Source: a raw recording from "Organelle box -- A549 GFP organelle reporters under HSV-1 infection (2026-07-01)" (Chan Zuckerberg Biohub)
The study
Live A549 human lung adenocarcinoma cells, each well carrying one GFP-tagged organelle marker, are filmed uninfected or infected with mCherry-tagged herpes simplex virus 1 (HSV-1) at MOI 3, on a spinning-disk confocal. For this marker there are 9 uninfected fields (well A3) and 16 infected fields (well B3).

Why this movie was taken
It is one uninfected control field, from well A3, for comparison with infected fields; it was not chosen for what it shows. Top left: GFP-tagged SLC3A2, a plasma membrane marker, as a maximum projection that may not span the cells' whole depth. Top right: label-free phase reconstructed from brightfield, one plane. Bottom left: the virus's mCherry channel, one plane. Bottom right: Hoechst (DNA), one plane. There are 7 frames, at 0, 3, 6, 9, 12, 15 and 18 h after virus was added to the infected wells; 0.351 µm per pixel. Cells can move, divide or detach unseen between frames. Contrast is fixed, with gamma 0.7 for fluorescence, and the brightest parts can saturate. Bleaching, drift and focus are uncorrected. Fields of one well may overlap and are not independent replicates.

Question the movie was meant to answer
Without virus, what do the cells, their SLC3A2 signal and their nuclei look like over 18 h, and what, if anything, changes?

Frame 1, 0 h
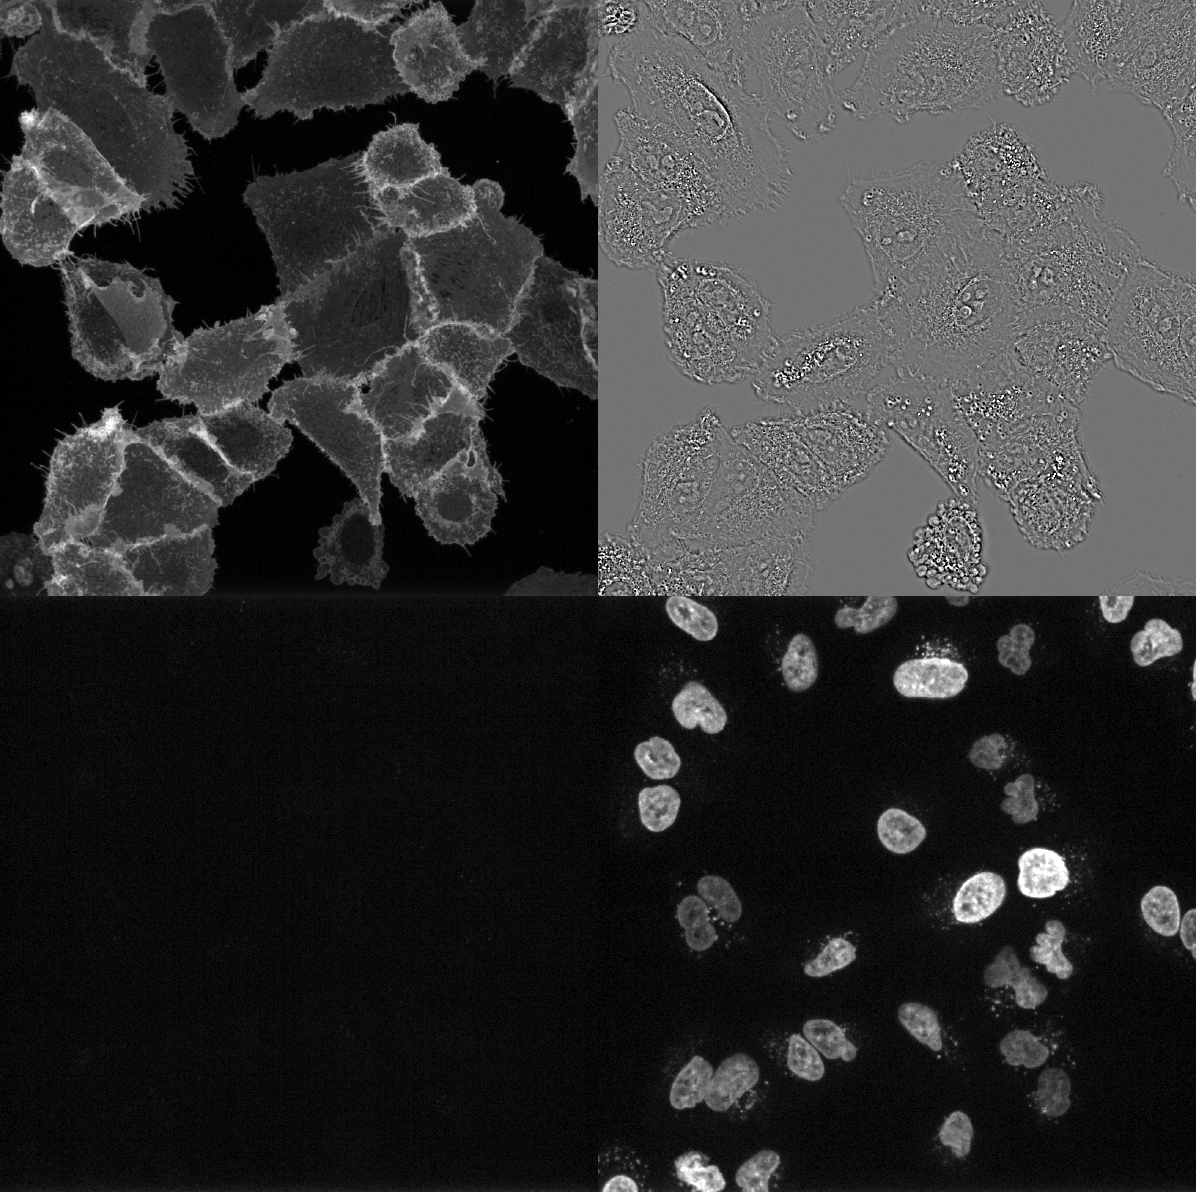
These A549 cells, an epithelial line from a lung adenocarcinoma, grow as adherent islands. SLC3A2 (CD98 heavy chain) is a single-pass glycoprotein that, in other work, carries amino-acid transporters such as LAT1 and xCT to the plasma membrane and also binds β-integrins. Its tag therefore reports both cell surface shape and where this cargo sits. HSV-1 would be expected to remodel nuclei, adhesion and membrane traffic. This well shows what the cells do without it, and accordingly the virus channel is empty.

At 0 h the islands are subconfluent. SLC3A2 is strongest along cell–cell contacts, where two membranes meet and stand upright, and it also coats fine protrusions, probably filopodia or retraction fibres, at free edges. Broad, flat cells look dimmer than compact ones, probably because less membrane is stacked in the projection, although tag expression could also differ.

The nuclei are in interphase, with no clear mitotic figures. Some are smooth ovals, others deeply lobed, and their Hoechst brightness varies with DNA content, dye uptake or focus. Hoechst puncta beside many nuclei are probably dye held in lysosomes, though mitochondrial DNA is possible. One cell at the lower edge of the central island is covered in blebs, yet its nucleus is not fragmented, so it is stressed or perhaps starting to die.

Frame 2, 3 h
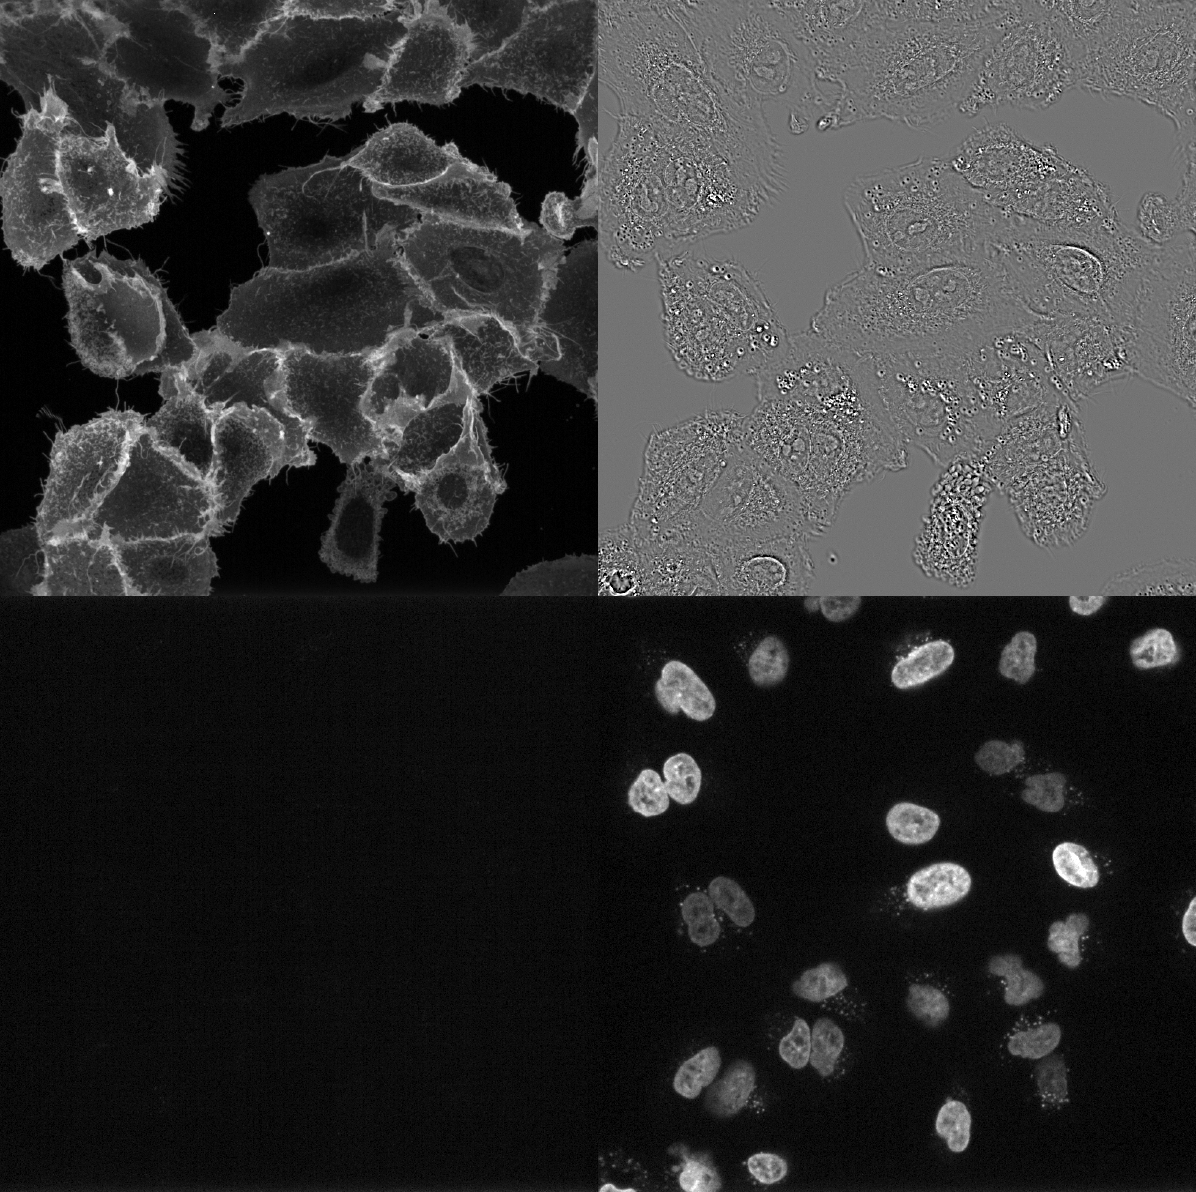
The uninfected islands are rearranging by migration rather than growing or dying. The two compact cells at upper left have swung around each other, their nuclei going from stacked to side by side, and they overlie more of the broad flat cell beside them. The central island has spread toward the lower-left cells, narrowing the gap between the groups. SLC3A2 still marks contacts and edge protrusions, so the marker stays at the surface while contacts are rebuilt, presumably by adhesion turnover and actin-driven protrusion.

The blebbed cell is only partly recovered. It has lengthened, and its large blebs have given way to smaller ones that still roughen its surface and scallop its SLC3A2-lined edge, while the nucleus stays intact. This weakens the earlier suggestion that it was starting to die; the blebs probably reflect cortical contractility that is easing.

No mitotic figures are visible, though a division could fall between frames. The brightest nucleus is now narrower, with a bright streak, perhaps a fold as its cell was squeezed or reshaped; tilt or focus could also contribute. The virus channel remains empty, so such shape changes occur without infection.

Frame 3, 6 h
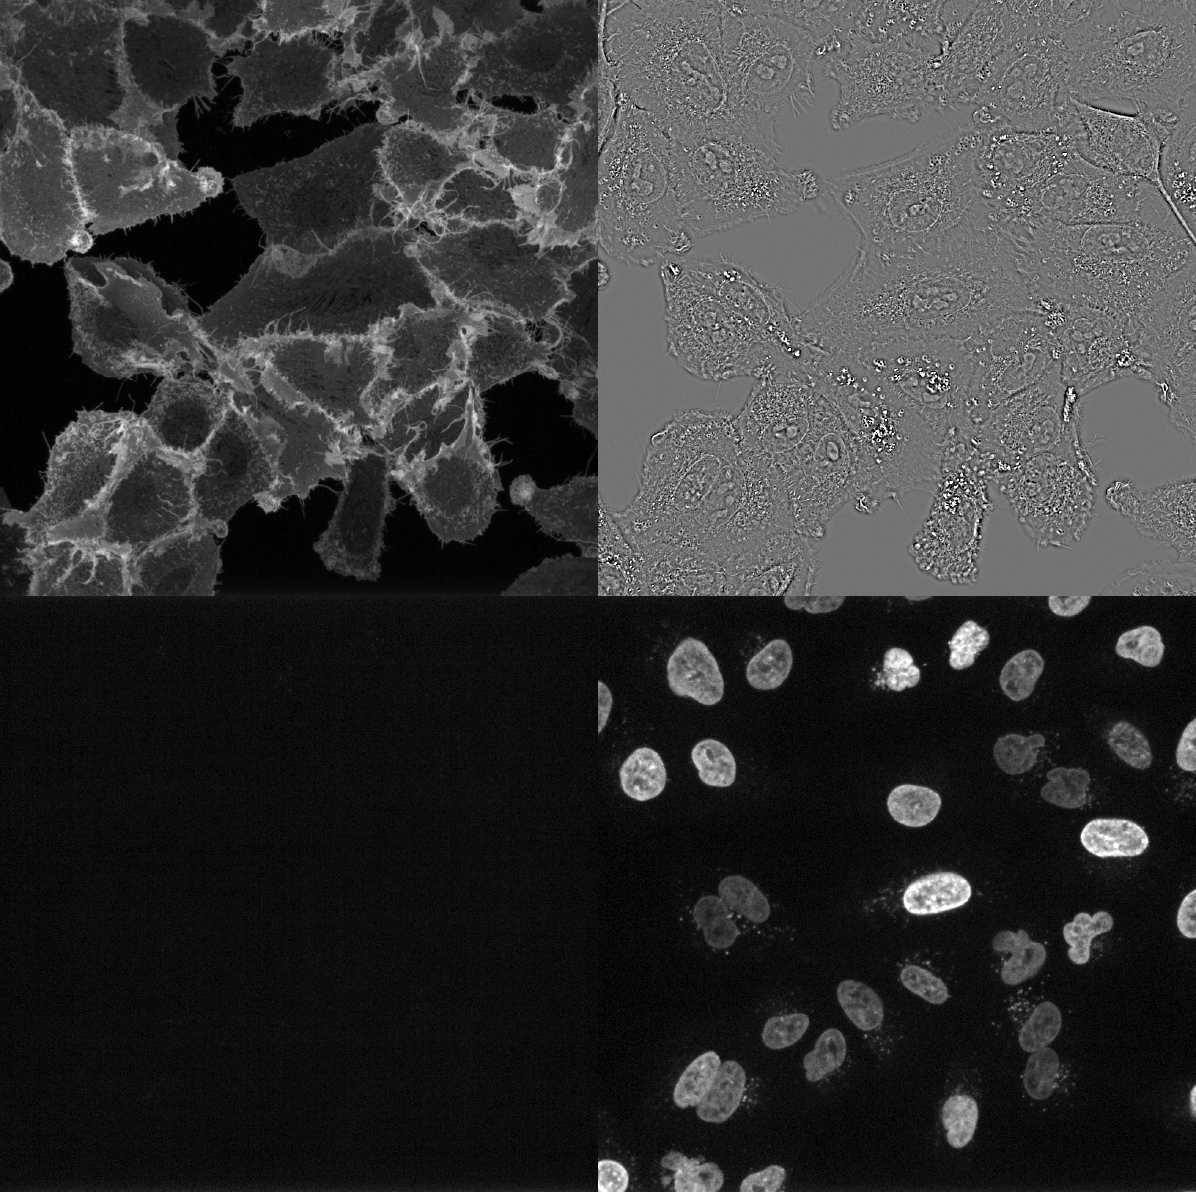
One cell has probably divided unseen between frames. The broad flat cell at the top of the field, which had a single large oval nucleus at 3 h, has been replaced by two smaller cells side by side, each with a small, bright, knobbly nucleus. This fits early G1, when chromatin is still partly compacted and nuclei have yet to expand and smooth. The cells have already re-spread, and SLC3A2 lines their shared border. Mitosis itself was not caught, so migration and replacement remain possible, but the control cells are probably cycling.

Islands are also joining. Cells have filled much of the gap between the upper row and the central island at right, including one with a nucleus new to this area that probably crawled in. The two compact cells at upper left have spread, pulling their nuclei apart.

The streaked nucleus is again a broad oval, supporting reversible deformation or tilt rather than damage. The virus channel is still empty.

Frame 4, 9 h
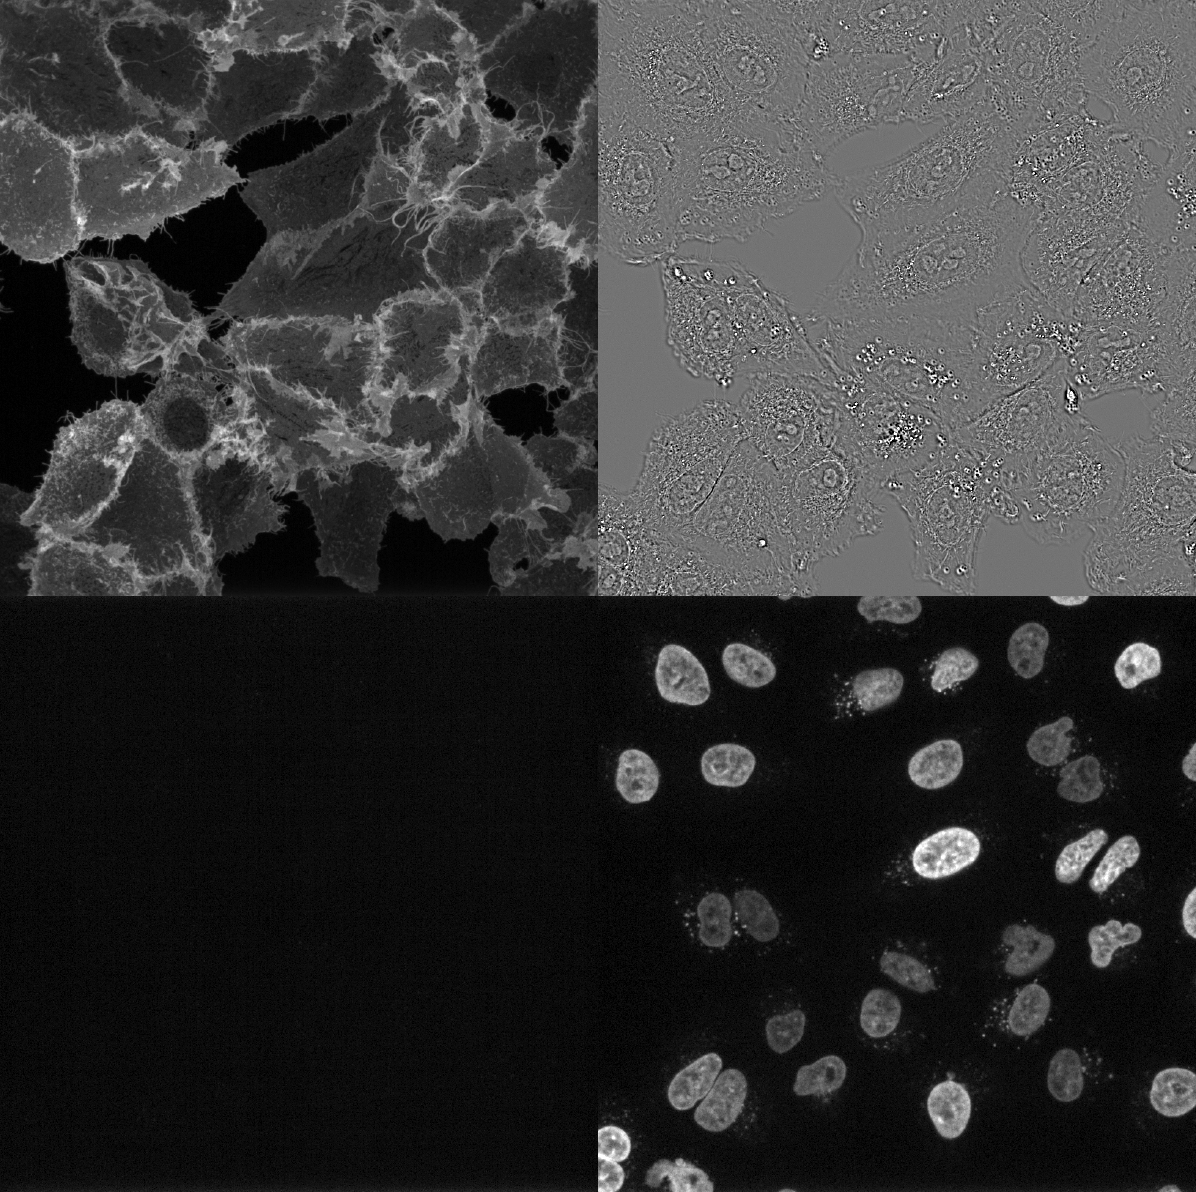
The control cells are probably still cycling. In the right part of the central island, the very bright oval nucleus seen at 6 h has been replaced by two narrower, parallel nuclei, each dimmer than it was and matching in texture. SLC3A2 lines the border between their cells, as expected of daughters that have divided and re-spread. Mitosis again fell between frames. A dimmer nucleus just above has also disappeared from its position, so rearrangement of neighbours is the alternative; against it, the two new nuclei hold about half of the old one's Hoechst signal each.

The presumed daughters at the top now have larger, smoother and dimmer nuclei. This supports the early G1 reading, with chromatin decondensing as the nuclei expand.

Migration and spreading are closing the sheet. Cells have narrowed the upper gap, and the left-hand cell has lost its terminal bleb and extended a tapered front almost to the central cell. The cell at the lower edge that was covered in blebs has now smoothed and flattened around an intact nucleus, so its blebbing was reversible. SLC3A2 stays on contacts and fine protrusions. A strongly lobed nucleus at right persists without fragmenting, so lobing here need not mean death or infection.

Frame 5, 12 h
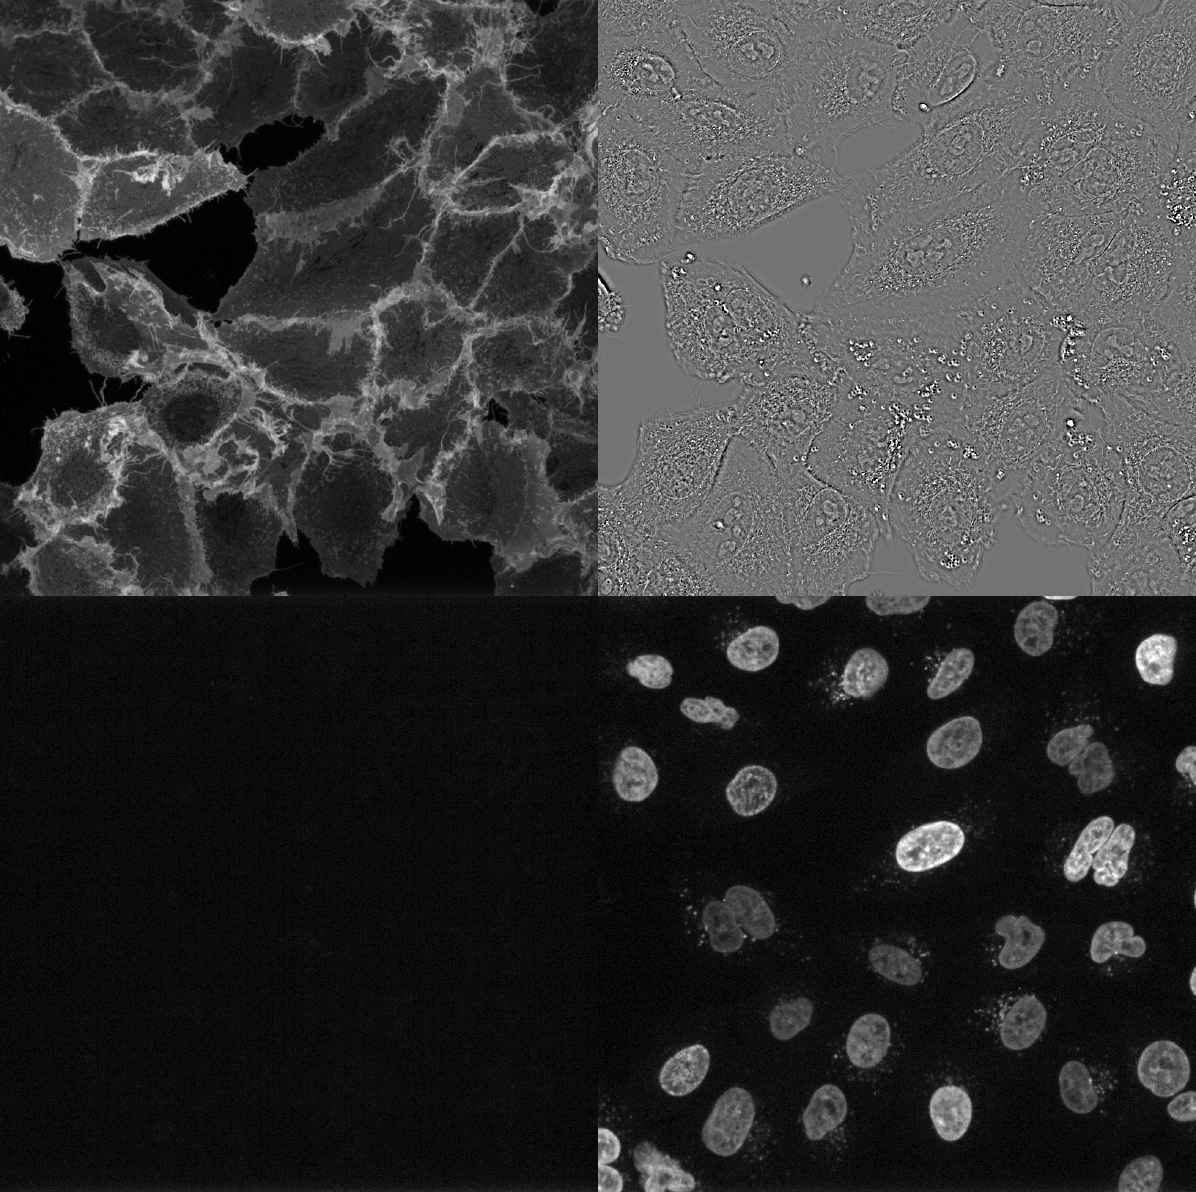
A third division has probably fallen between frames. The flat cell at upper left, with its large oval nucleus, has given way to two cells sharing a new SLC3A2-lined border, each with a small nucleus, one of them strongly knobbly. As before, this fits early G1, though mitosis was not seen. The earlier presumed daughters at right now have longer, larger nuclei pressed together, as expected as G1 nuclei expand; their indented outlines probably reflect crowding.

The sheet is also consolidating. In the upper right, a tuft of long SLC3A2-positive protrusions has been replaced by straighter contact lines, probably as overlapping edges settled into stable junctions. The upper gap has shrunk, a lower-edge cell has spread, and two abutting nuclei at lower left have separated as their cells moved.

The nucleus of the tapered left-hand cell has become coarser in texture, with clumps inside and a bright rim, perhaps early chromatin condensation, though focus could do this. One of the two separated nuclei at lower left shows a milder version of the same change. The virus channel remains empty.

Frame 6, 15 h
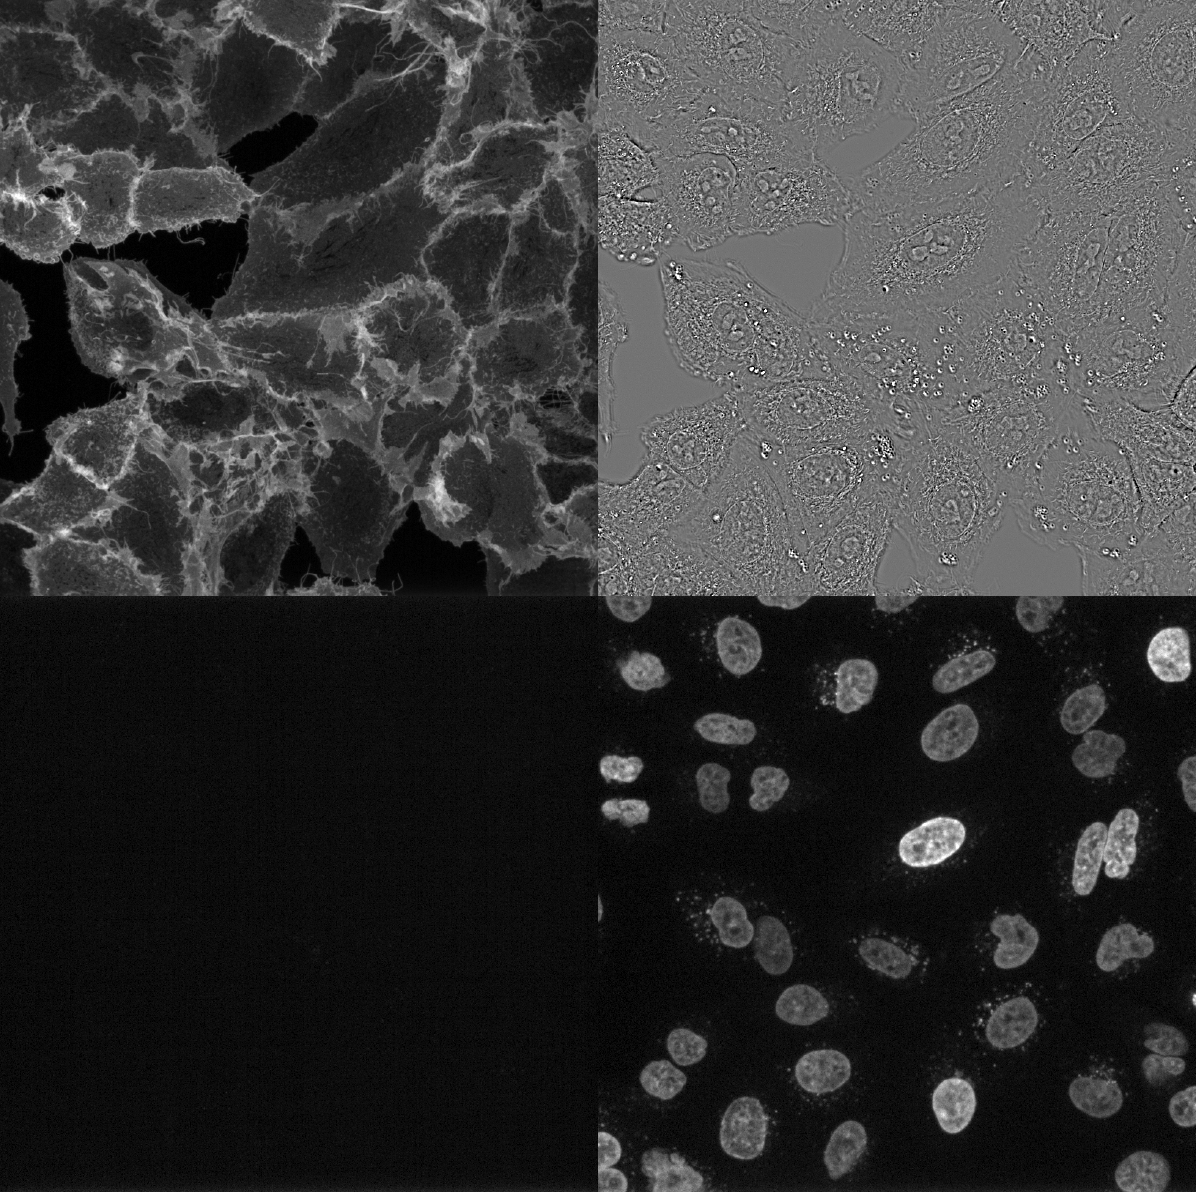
Proliferation is the main change: as many as four cells have probably divided unseen since 12 h. The tapered left-hand cell has given way to two compact cells with an SLC3A2-lined border and two smaller, dimmer nuclei. This supports the suggestion that its coarse chromatin was condensing before mitosis. Its far-left neighbour is also replaced by two cells, whose small, bright, irregular nuclei and compact, SLC3A2-rich bodies suggest the most recent division. A third pair of small nuclei at lower left, replacing the other coarse-textured nucleus, fits the same reading. A fourth pair, pressed together near the lower right edge, stands where one large round nucleus lay at 12 h; it is less certain because cells could have moved in.

A further cell, cut by the right edge, has rounded up, and the sliver of its chromatin in view is very bright. It is probably in mitosis, though too little is visible to tell its stage.

The knobbly nucleus of the 12 h upper-left daughters is now a larger, smoother oval, as expected of G1 expansion. At the left edge, a rounded cell has flattened and elongated. SLC3A2 stays on contacts and protrusions, so surface localisation is maintained while cells divide. The virus channel remains empty.

